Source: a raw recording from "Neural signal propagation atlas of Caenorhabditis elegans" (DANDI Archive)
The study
The authors stimulate head neurons one at a time with light while imaging calcium across the head, to measure how activity passes between neurons and compare this with the anatomical wiring.

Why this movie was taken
It is one excerpt from one of 113 wild-type-background recordings, not chosen for what it shows. Worm 50 is an immobilized, awake L4 larva of strain AML462. Neurons carry the nuclear calcium indicator GCaMP6s (brighter means more calcium) and the light-activated actuator GUR-3/PRDX-2. Left: fluorescence; small spots are neuronal nuclei, much larger blobs probably not neurons. Right: dF/F against the first 7 s, orange up, blue down, saturating at ±100%, each frame averaged with the one before. A ring marks the laser's aim from 3 s before a pulse, red during it. Two-photon pulses: neuron VB2, 7.5–8.0 s; an unidentified neuron, 38.2–38.7 s. The clip runs 0–58.99 s at 2 volumes/s. Each frame is a maximum projection of about 25 planes, so depth is lost and nuclei can overlap. Motion and bleaching are uncorrected; movement gives paired orange and blue edges, and a flash only during a pulse may be laser artefact. No scale is recorded; the view may be rotated or mirrored.

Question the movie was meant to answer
Does calcium change in the targeted neuron or in other neurons after each pulse, and if so where, when and in which direction?

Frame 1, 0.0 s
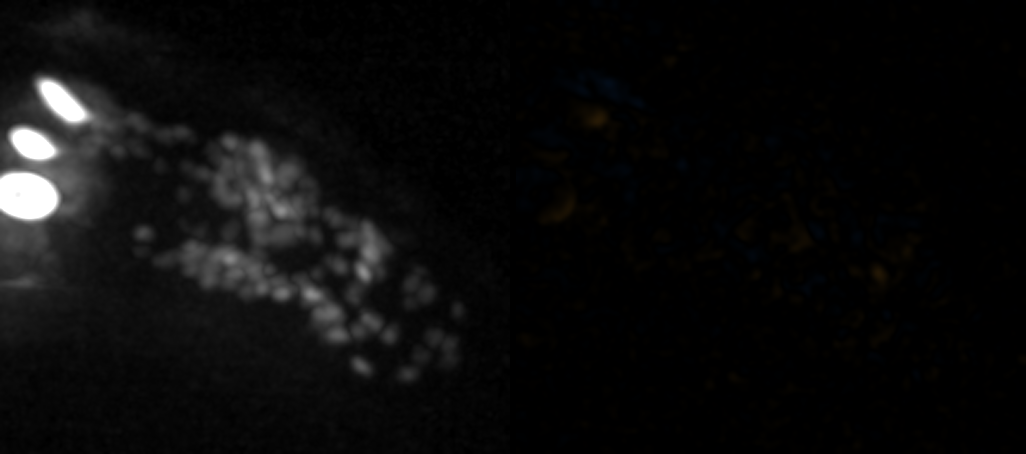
The head nervous system of an immobilized, awake L4 worm is near its resting baseline, a few seconds before any stimulus. Its neuronal nuclei are packed into ganglia, seen as two dense bands flanking a darker core that is probably the pharynx, with sparser nuclei toward the tapering end, probably the nose. The three much larger, saturated bodies at the opposite end are probably coelomocytes, scavenger cells whose brightness says nothing about neural activity.

C. elegans neurons communicate largely through graded voltage changes, chemical synapses, gap junctions and diffusing neuropeptides. Depolarization opens voltage-gated calcium channels; the calcium rise reaches the nucleus, where GCaMP6s reports it with some lag. GUR-3 with PRDX-2 lets light excite a chosen cell. The first target will be VB2, a cholinergic motor neuron known to drive ventral body muscle during forward movement, so the pulse tests whether its excitation spreads to partners or back into head circuits.

At present the dF/F map holds only faint, scattered rises and falls, with no nucleus or ganglion clearly departing from baseline. The weak paired edges at the large bodies fit slight movement. Differences in resting brightness between nuclei may reflect indicator expression or overlap in depth as much as calcium.

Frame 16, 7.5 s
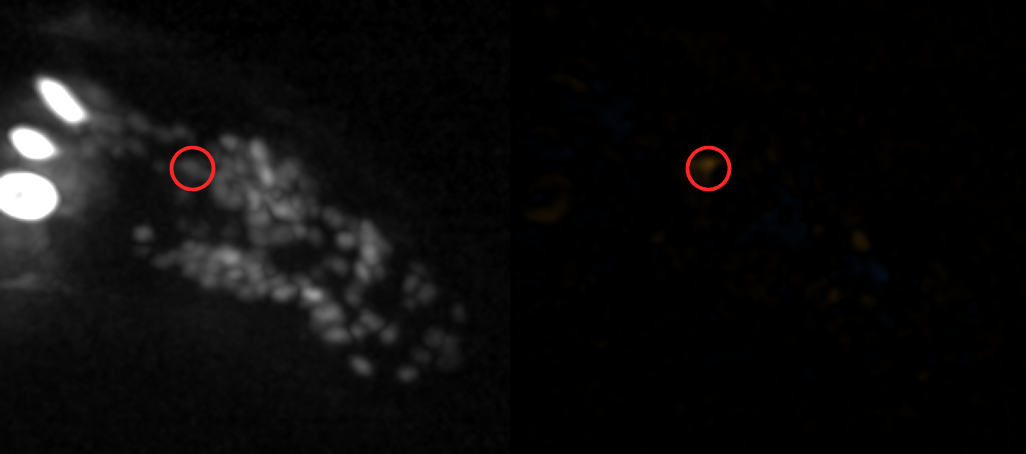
VB2 is now receiving its light pulse, and fluorescence at its nucleus, just behind the dense ganglion on the side toward the large bodies, roughly doubles in this frame. The target site stayed at baseline until the pulse, so the light caused the jump, but a doubling within a single half-second volume is abrupt for nuclear GCaMP6s, which follows calcium with a lag. Light generated by the laser itself is therefore at least as likely as a calcium rise. GUR-3, with the peroxide-sensing PRDX-2, should depolarize the cell and open its calcium channels, so a true response should outlast the pulse. The dF/F map shows a smaller rise because averaging with the preceding frame dilutes it.

No other neuron has clearly responded. The faint rises and falls nearer the nose sit side by side and resemble the pre-pulse flicker, so slight movement explains them better than spread from VB2. VB2 belongs to the retrovesicular ganglion and anterior ventral cord, so the targeted side of the head is probably ventral.

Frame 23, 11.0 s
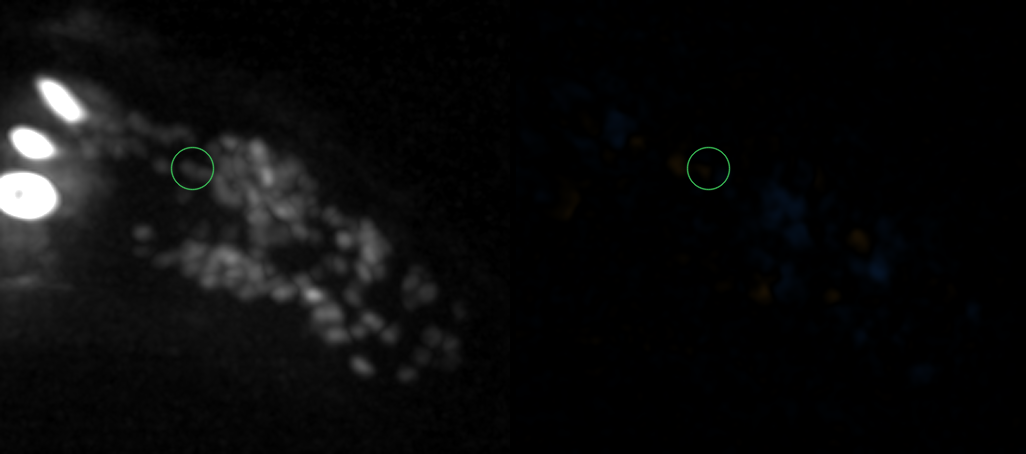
VB2's pulse-time signal has vanished, but its calcium is edging up again about 3 s after the light. In the fluorescence the signal is strongest at 7.5 s, about half as large at 8.0 s and back at baseline by 9.0 s; the dF/F map seems to strengthen at 8.0 s only because it averages neighbouring frames. Nuclear GCaMP6s usually takes seconds to dim after a real rise, so that flash was mainly laser light. From 10.5 to 11.0 s VB2 brightens to roughly 30% above rest, small but beyond its earlier fluctuation, and this may be the start of a true response. A site just behind it, toward the large bodies, is equally faint and not yet convincing.

A set of nuclei in the inner part of the targeted ganglion and nearer the nose held steady through the pulse, then began to dim at about 10 s and has lost around 10–15% by 11.0 s. Other nuclei in the same field have not dimmed, and the head has hardly moved, so bleaching and drift explain this poorly. Falling calcium in part of the network is likelier. It starts together with the VB2 rise, so direct inhibition by VB2 is not shown.

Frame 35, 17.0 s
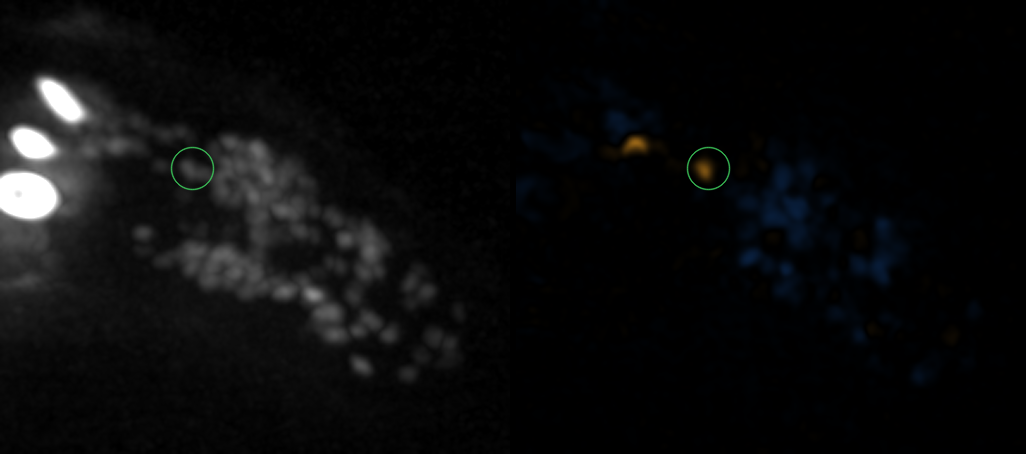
VB2 is in a slow calcium rise that began about 3 s after its pulse and is still climbing. Its GCaMP6s fluorescence goes from roughly 30% above rest at 11.0–12.0 s to about 125% above at 17.0 s, long after the light went off, which rules out stray laser light. A second cell further back toward the large bodies, probably in the ventral cord, brightens over the same seconds to about 140% above rest. Its gain is some ten times larger than the dimming on its flank, so displacement cannot explain it and it is probably a real calcium rise.

The second cell starts within about a second of VB2, which argues against slow relay from one to the other. A delayed effect of the pulse is possible, but shared drive to motor neurons, through synapses, gap junctions or a spontaneous network change, fits equally well.

The dimming set has now lost about a quarter of its fluorescence on average, and up to 40% in single nuclei. It includes a bright neuron in the ganglion opposite VB2, so it is not confined to VB2's neighbours. Nuclei between them stay within a few percent of baseline, so calcium is probably falling in a subset of neurons. In other worms, neurons active during forward runs, such as AVB, and those active during reversals, such as AVA, RIM and AIB, form separate sets (PMC8570696); a switch between such sets is one guess, but these cells are not identified.

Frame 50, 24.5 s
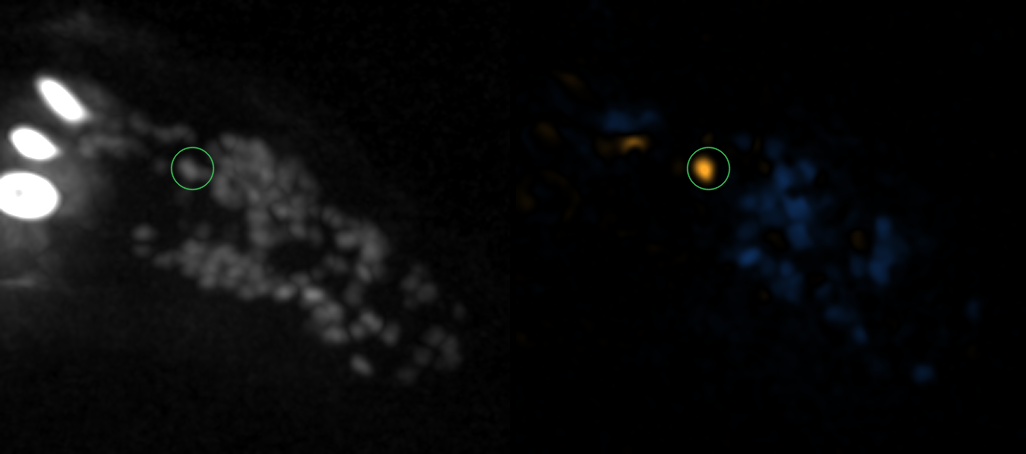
VB2 has climbed to a high-calcium plateau. Its GCaMP6s fluorescence grows from 17.0 s to about 21 s, when it is more than three times its resting level, and then holds there through 24.5 s with only frame-to-frame scatter. Calcium still high some 16 s after the pulse suggests continuing entry, probably from sustained depolarization, rather than slow clearance of one brief pulse. The forward-command neuron AVB, electrically coupled to B-type motor neurons (PMC2694797), could hold VB2 up during a lasting network state; lingering GUR-3 signalling is another possibility. The movie cannot separate a delayed light effect from spontaneous activity.

The second cord cell peaked at about 17–18 s and has begun a slow decline, though it is still roughly double its resting level. It therefore shared VB2's onset but not its plateau, which suggests a common trigger followed by separate calcium control in each cell.

Dimming continues in the targeted ganglion, nearer the nose and in the bright neuron opposite: the set now averages about a third below baseline, and its deepest members about half. This deepening runs alongside VB2's climb, as expected if both belong to one network change, but timing alone does not show that VB2 inhibits those neurons. No other neuron shows a comparable sustained rise.

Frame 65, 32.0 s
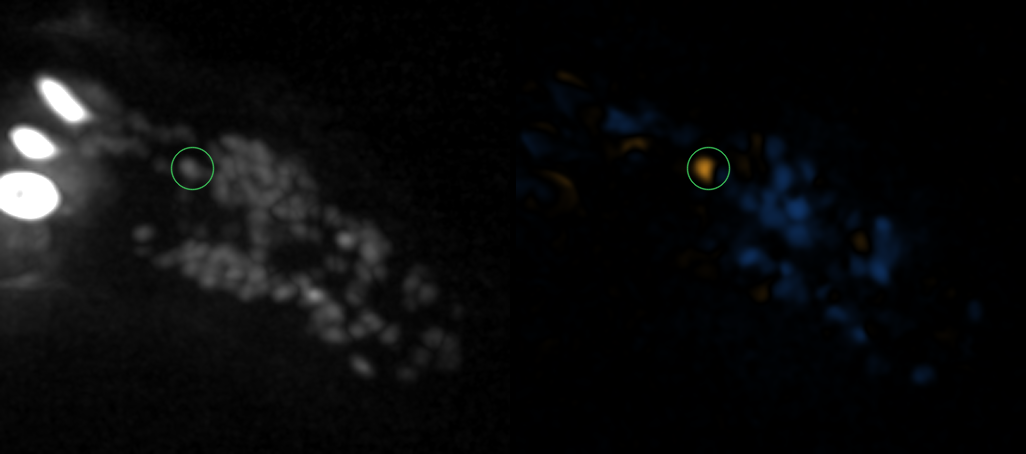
VB2 stays in its high-calcium state with no further rise: its GCaMP6s fluorescence remains about three times the resting level through 30 s and is only slightly lower at 31.0–32.0 s, within its frame-to-frame scatter. The dim flank on the nucleus and stronger edges at a coelomocyte mean that slight movement may explain even that. Calcium this high some 24 s after the pulse strengthens the case for continuing entry, perhaps from persistent network drive, but does not show that the light started it.

The second cord cell keeps declining, to roughly half above rest, so the shared rise has now separated into a transient in one cell and a plateau in the other.

The dimmed set reaches its lowest level at about 30 s, nearly 40% below baseline on average, with the bright neuron opposite VB2 at less than half its starting brightness. A nucleus near the nose looks slightly brighter at 26.0 s and again at 31.0–32.0 s, with similar edges at the coelomocyte each time, so displacement is likelier than recruitment by VB2. The system therefore enters the second stimulus with VB2 high and many neurons low, far from its initial baseline.

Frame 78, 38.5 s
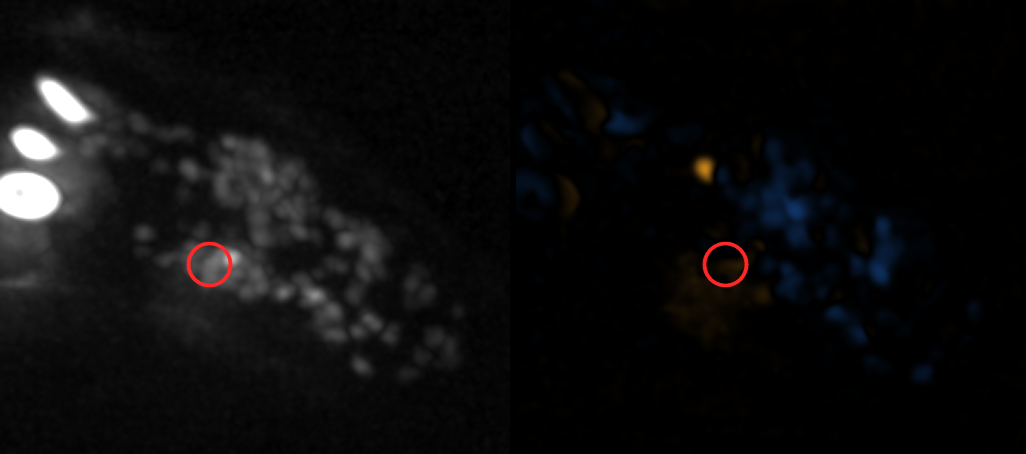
The second target, an unidentified neuron in the ganglion opposite VB2, is now receiving its pulse, but a calcium response in it is not yet established. Fluorescence at the target rises by nearly half in this frame, and a nucleus at its nose-ward edge brightens more. A diffuse glow appears at the same moment and extends beyond the ganglion into tissue with no visible nuclei. That spread points to laser-excited light rather than synaptic recruitment, and it could account for the local brightening too. A real GUR-3 response should outlast the light and may be delayed.

The nose-ward nucleus had already changed course before the light: it was the strongly dimmed neuron of this ganglion, and from about 32.5 s it recovered from roughly half to more than three-quarters of its initial brightness. Some other dimmed neurons recovered slightly over the same seconds. The network was therefore already shifting, which complicates any reading of what follows.

VB2 remains high, at nearly three times rest some 30 s after its own pulse, though it has slipped a little from its peak. The second cord cell is almost back to baseline, and the slight rise near the nose faded by 34.0 s, which supports displacement over recruitment.

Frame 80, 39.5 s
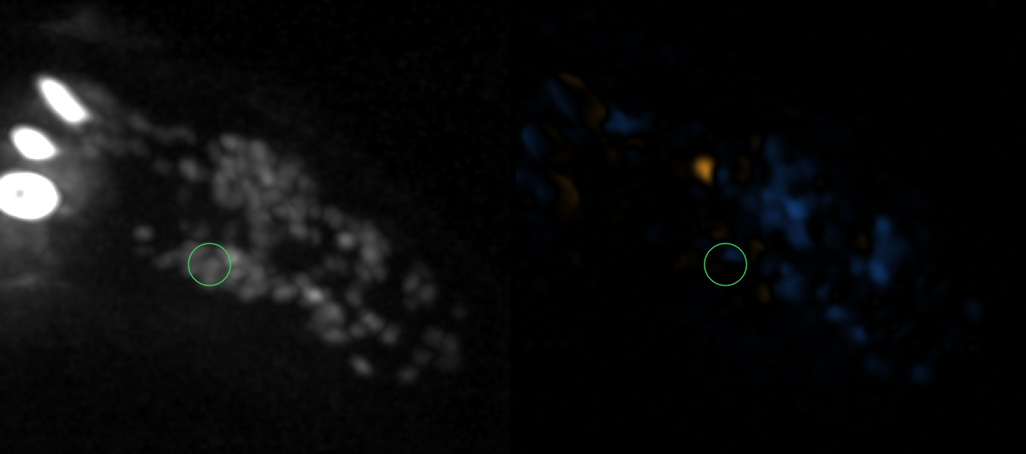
The second target shows no sustained calcium rise in the first second after its pulse. Fluorescence at the target is back at baseline by 39.0 s, and the glow that lingers in the dF/F map then is only averaging across the pulse. The bright nucleus at the target's nose-ward edge outlasts the glow slightly in the fluorescence, but has lost most of its jump by 39.5 s. Such a fast loss fits laser-excited light better than GCaMP6s, which usually takes seconds to dim, though a small, brief calcium rise in that nucleus cannot be excluded.

Inside the aim, the tissue just nose-ward of its centre is now distinctly dimmer than before the pulse. It was already about a fifth below its initial level and drops to about two-fifths below. A change this sudden and local could be a small displacement or loss of indicator fluorescence caused by the beam, and it is no evidence for inhibition.

VB2 stays high and the dimmed neurons stay low, so the pulse has not visibly disturbed the existing network state. VB2's own slow rise shows that a delayed response remains possible.

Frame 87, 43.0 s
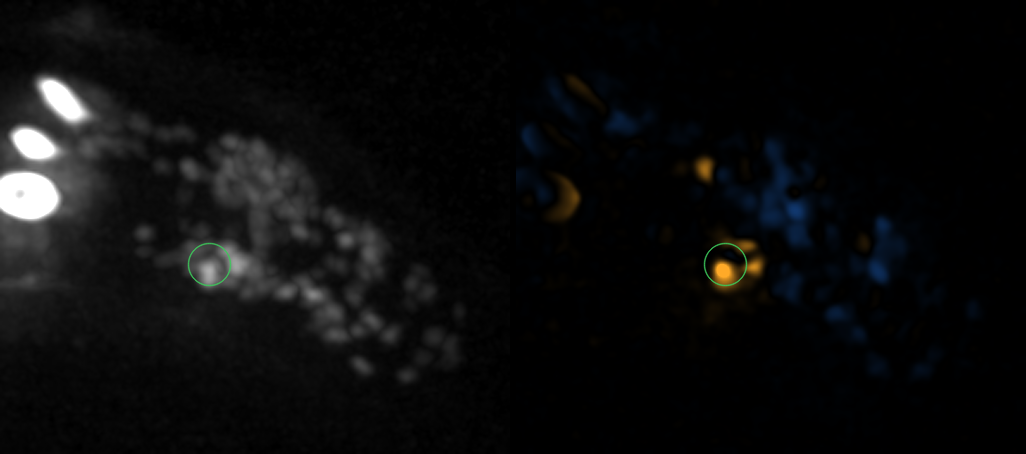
The neuron at the second target now mounts a strong delayed calcium rise. GCaMP6s begins to climb between 40.0 and 40.5 s, about 1.5 s after the light went off, and by 42.5 s fluorescence at the first bright spot, close to the centre of the aim, has about tripled. Stray light cannot explain that, and movement is unlikely because no dim flank of matching strength appears. The timing fits light-evoked excitation through GUR-3, perhaps slow to open enough calcium channels, though one trial cannot exclude coincidence.

A companion at the nose-ward edge starts within about half a second of the target and reaches two and a half times its resting level by 43.0 s. Another beside it rises more weakly, clear by 42.0 s. The far side of the main bright spot, away from VB2, also joins about a second after the first spot. The near-simultaneous start of the companion suits cells excited directly by spread of the laser, or tight electrical coupling, at least as well as chemical relay. Blur from the bright target probably adds to the surrounding halo, though the distinct peaks suggest separate nuclei.

VB2 stays elevated and most dimmed neurons stay low, so any spread remains local so far.

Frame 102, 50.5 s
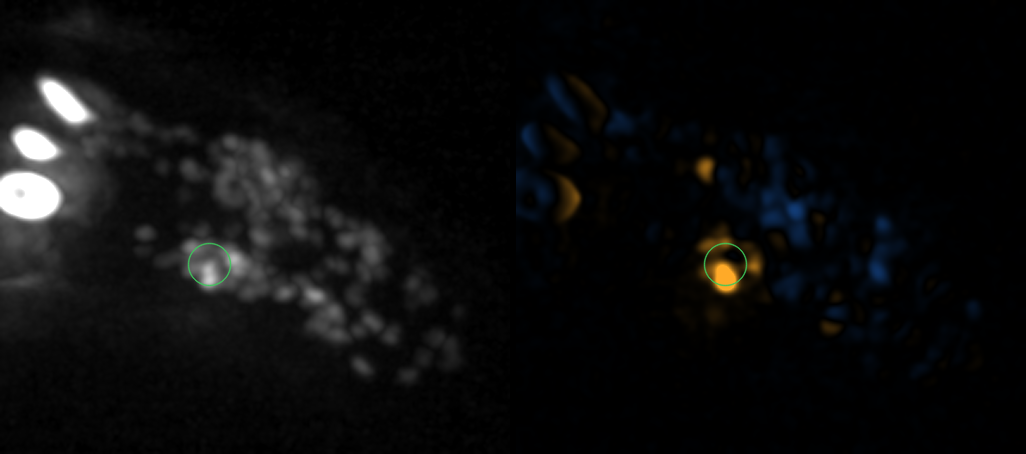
The neuron responding at the second target reaches its calcium peak and begins to ease. Its brightest part is about three and a half times rest at 44–47 s and has fallen modestly by 50.5 s, 12 s after the light; the map saturates at +100% and hides this fall. The part that rose first, nearest the centre of the aim, stays at about three times rest. Such slow relaxation suggests continuing depolarization and calcium entry, perhaps from prolonged GUR-3 signalling. The early and late parts may be two neighbouring cells, so which one was the target is uncertain.

Activity meanwhile moves through neighbours. The nose-ward companion peaks at 43.5–44.5 s and then weakens, while nuclei on the side toward VB2 build up, one reaching double its rest level by about 45 s and another still climbing at 50.5 s. Their different time courses argue against blur alone and hint at staggered local recruitment, although overlap could contribute.

The wider network changes too. Two dimmed neurons in VB2's ganglion recover: one is back at baseline by about 43–44 s and the other climbs from about 40% to 10% below it. Further toward the nose along the target's band, a quiet neuron starts to brighten at 50.0 s. Whether this spreads from the target or is spontaneous is open. VB2 is slowly declining but still about two and a half times rest, and other dimmed neurons stay low.

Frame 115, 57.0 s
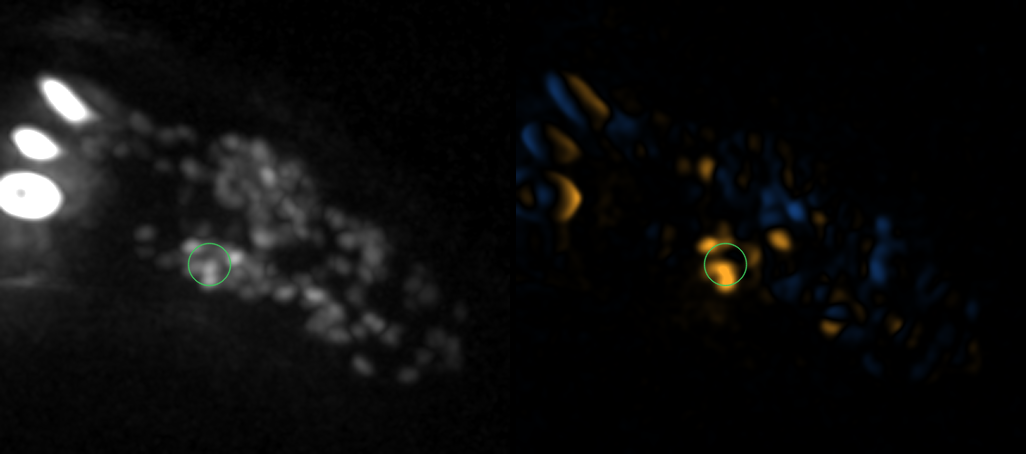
Calcium activity is shifting among neurons around and beyond the second target. The main responding nucleus is still well over twice its resting level more than 18 s after the light, but it is losing calcium: its brightest part has dropped from more than three times rest, and its saturated area in the map narrows to a crescent. Pumping and reduced entry probably explain this, since the fluorescence itself falls, although growing edges at the coelomocytes mean that movement also reshapes the outline.

The strongest new event is in a neuron further toward the nose along the same band, silent until 50 s, which more than doubles its fluorescence within about two seconds and has lost about half of that gain by 57.0 s. A nucleus beside the probable pharynx builds more slowly, from about 48 s, and is also doubled by 55–57 s. The cell on the side toward VB2 keeps growing as the nose-ward companion fades. These rises come some 10–14 s after the pulse, late for simple fast synaptic relay; slow network or peptide signalling, or spontaneous activity, could explain them.

In VB2's ganglion a neuron that had lost half its brightness now rises above its initial level, so the dimming was reversible and not bleaching, at least there. VB2 itself remains elevated but below its peak, and the most deeply dimmed neurons stay low.

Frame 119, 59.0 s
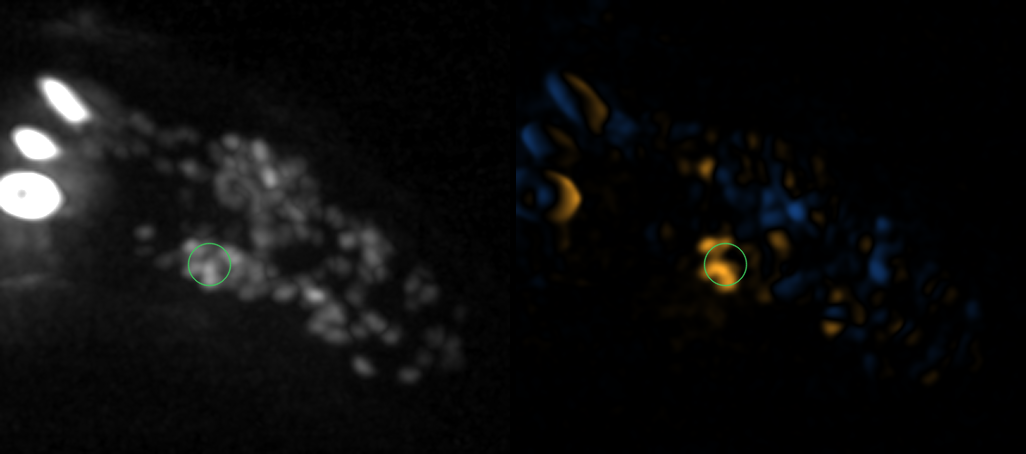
The neurons around the second target relax unevenly as the clip ends. The pharynx-side nucleus loses about half of its GCaMP6s gain by 59.0 s, and the companion on the nose-ward side is nearly back to rest. Calcium is probably being pumped out as entry slows, a seconds-long decline that suits this indicator. The main responding nucleus has lost about half of its peak gain but is still more than double its resting level over 20 s after the light, so its fall is real, even though slight movement or overlap makes its crescent broaden toward the coelomocytes. The spot toward VB2 persists at about double its rest level or more.

VB2 has declined slowly since its peak and ends a little above twice its resting level. The dimmed set has partly recovered on average, though its deepest members stay low.

Each pulse was thus followed by a delayed, lasting rise at or beside its target. The first also coincided with a transient rise in one cord cell and with falling calcium in many neurons; the second was followed by several staggered rises nearby and further toward the nose. With one trial each here, neither direct light activation nor synaptic spread is proven, and inhibition remains unsupported.

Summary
In these head neurons, depolarization opens calcium channels, and nuclear GCaMP6s reports the calcium rise with a lag. GUR-3/PRDX-2 should let light start that process in a chosen cell. VB2, a forward-movement motor neuron, doubled in brightness during its 7.5–8.0 s pulse, probably from laser light, and was back at baseline by 9.0 s. It then rose from about 10.5–11 s to more than three times rest near 21 s and declined slowly, still about twice rest at 59.0 s. A second cord cell rose with it, peaked at 17–18 s and was nearly back to baseline by 38 s. From about 10 s roughly four in ten of the resolved nuclei lost a quarter or more of their brightness, lowest near 30 s, while others did not change.

The second pulse (38.2–38.7 s) produced a diffuse glow, probably laser light. The target region then rose from 40.0–40.5 s, peaked at 44–47 s and had lost about half its gain by 59.0 s. A nose-ward companion rose almost with it and faded; cells toward VB2, beside the pharynx and further toward the nose followed between 43 and 55 s.

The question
The movie answers partly. Calcium increased at VB2 about 3 s after its pulse (11.0 and 17.0 s frames) and at the second target about 1.5 s after its pulse (43.0 s frame). The flashes at 7.5 and 38.5 s are explained better by the laser. After the first pulse one cord cell rose and many neurons in both ganglia fell (17.0–32.0 s frames). After the second, neighbours rose from about 40.5 s and more distant cells from about 48–50 s (43.0, 50.5 and 57.0 s frames). In four other worms of this dataset, each of eight pulses was also followed within seconds by a rise in a nucleus at or near the aim, among the largest in the head, which supports light activation of the aimed cells here. Spread is less certain: some neurons began to recover at about 32.5 s, before the second pulse, so the network was shifting on its own. The decreases began together with VB2's rise, so inhibition is not shown. Single trials and unknown identities leave the causes of the wider changes open.

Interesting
1. Both main rises began after the light ended and lasted for tens of seconds, long beyond the pulse. Slow GUR-3 signalling or a self-sustaining depolarized state could explain this. Confidence is high in the timing, moderate that light started the rises and low in the mechanism. Repeated and sham pulses, with and without GUR-3/PRDX-2, would test it.

2. Neurons around the second target rose in sequence: the companion within about half a second, cells toward VB2 over the next several seconds, and pharynx-side and nose-ward cells about 10–12 s after the pulse. This could mean direct excitation or fast coupling followed by slower peptide signalling, or a spontaneous network change. Confidence is moderate to high that several cells are involved and low on mechanism. Identifying the cells, then repeating the pulse in unc-13 (synaptic release) and unc-31 (dense-core vesicle release) mutants, would separate these routes.

3. The dimming started together with VB2's rise, deepened until about 30 s and partly reversed, with at least one neuron ending above its initial level. Neighbours stayed flat, and far fewer nuclei dimmed in the four other worms, so bleaching is unlikely. It could mark a switch between opposing network states: forward-active neurons such as AVB and reversal-active ones such as AVA and RIM are known to form separate sets (PMC8570696), and immobilized worms show such motor-command dynamics (PMC6624016). Confidence is moderate that calcium fell and low that this was a forward–reversal switch or caused by VB2. Identifying the dimmed neurons and comparing stimulated with unstimulated periods, using a calcium-insensitive nuclear reference, would test it.

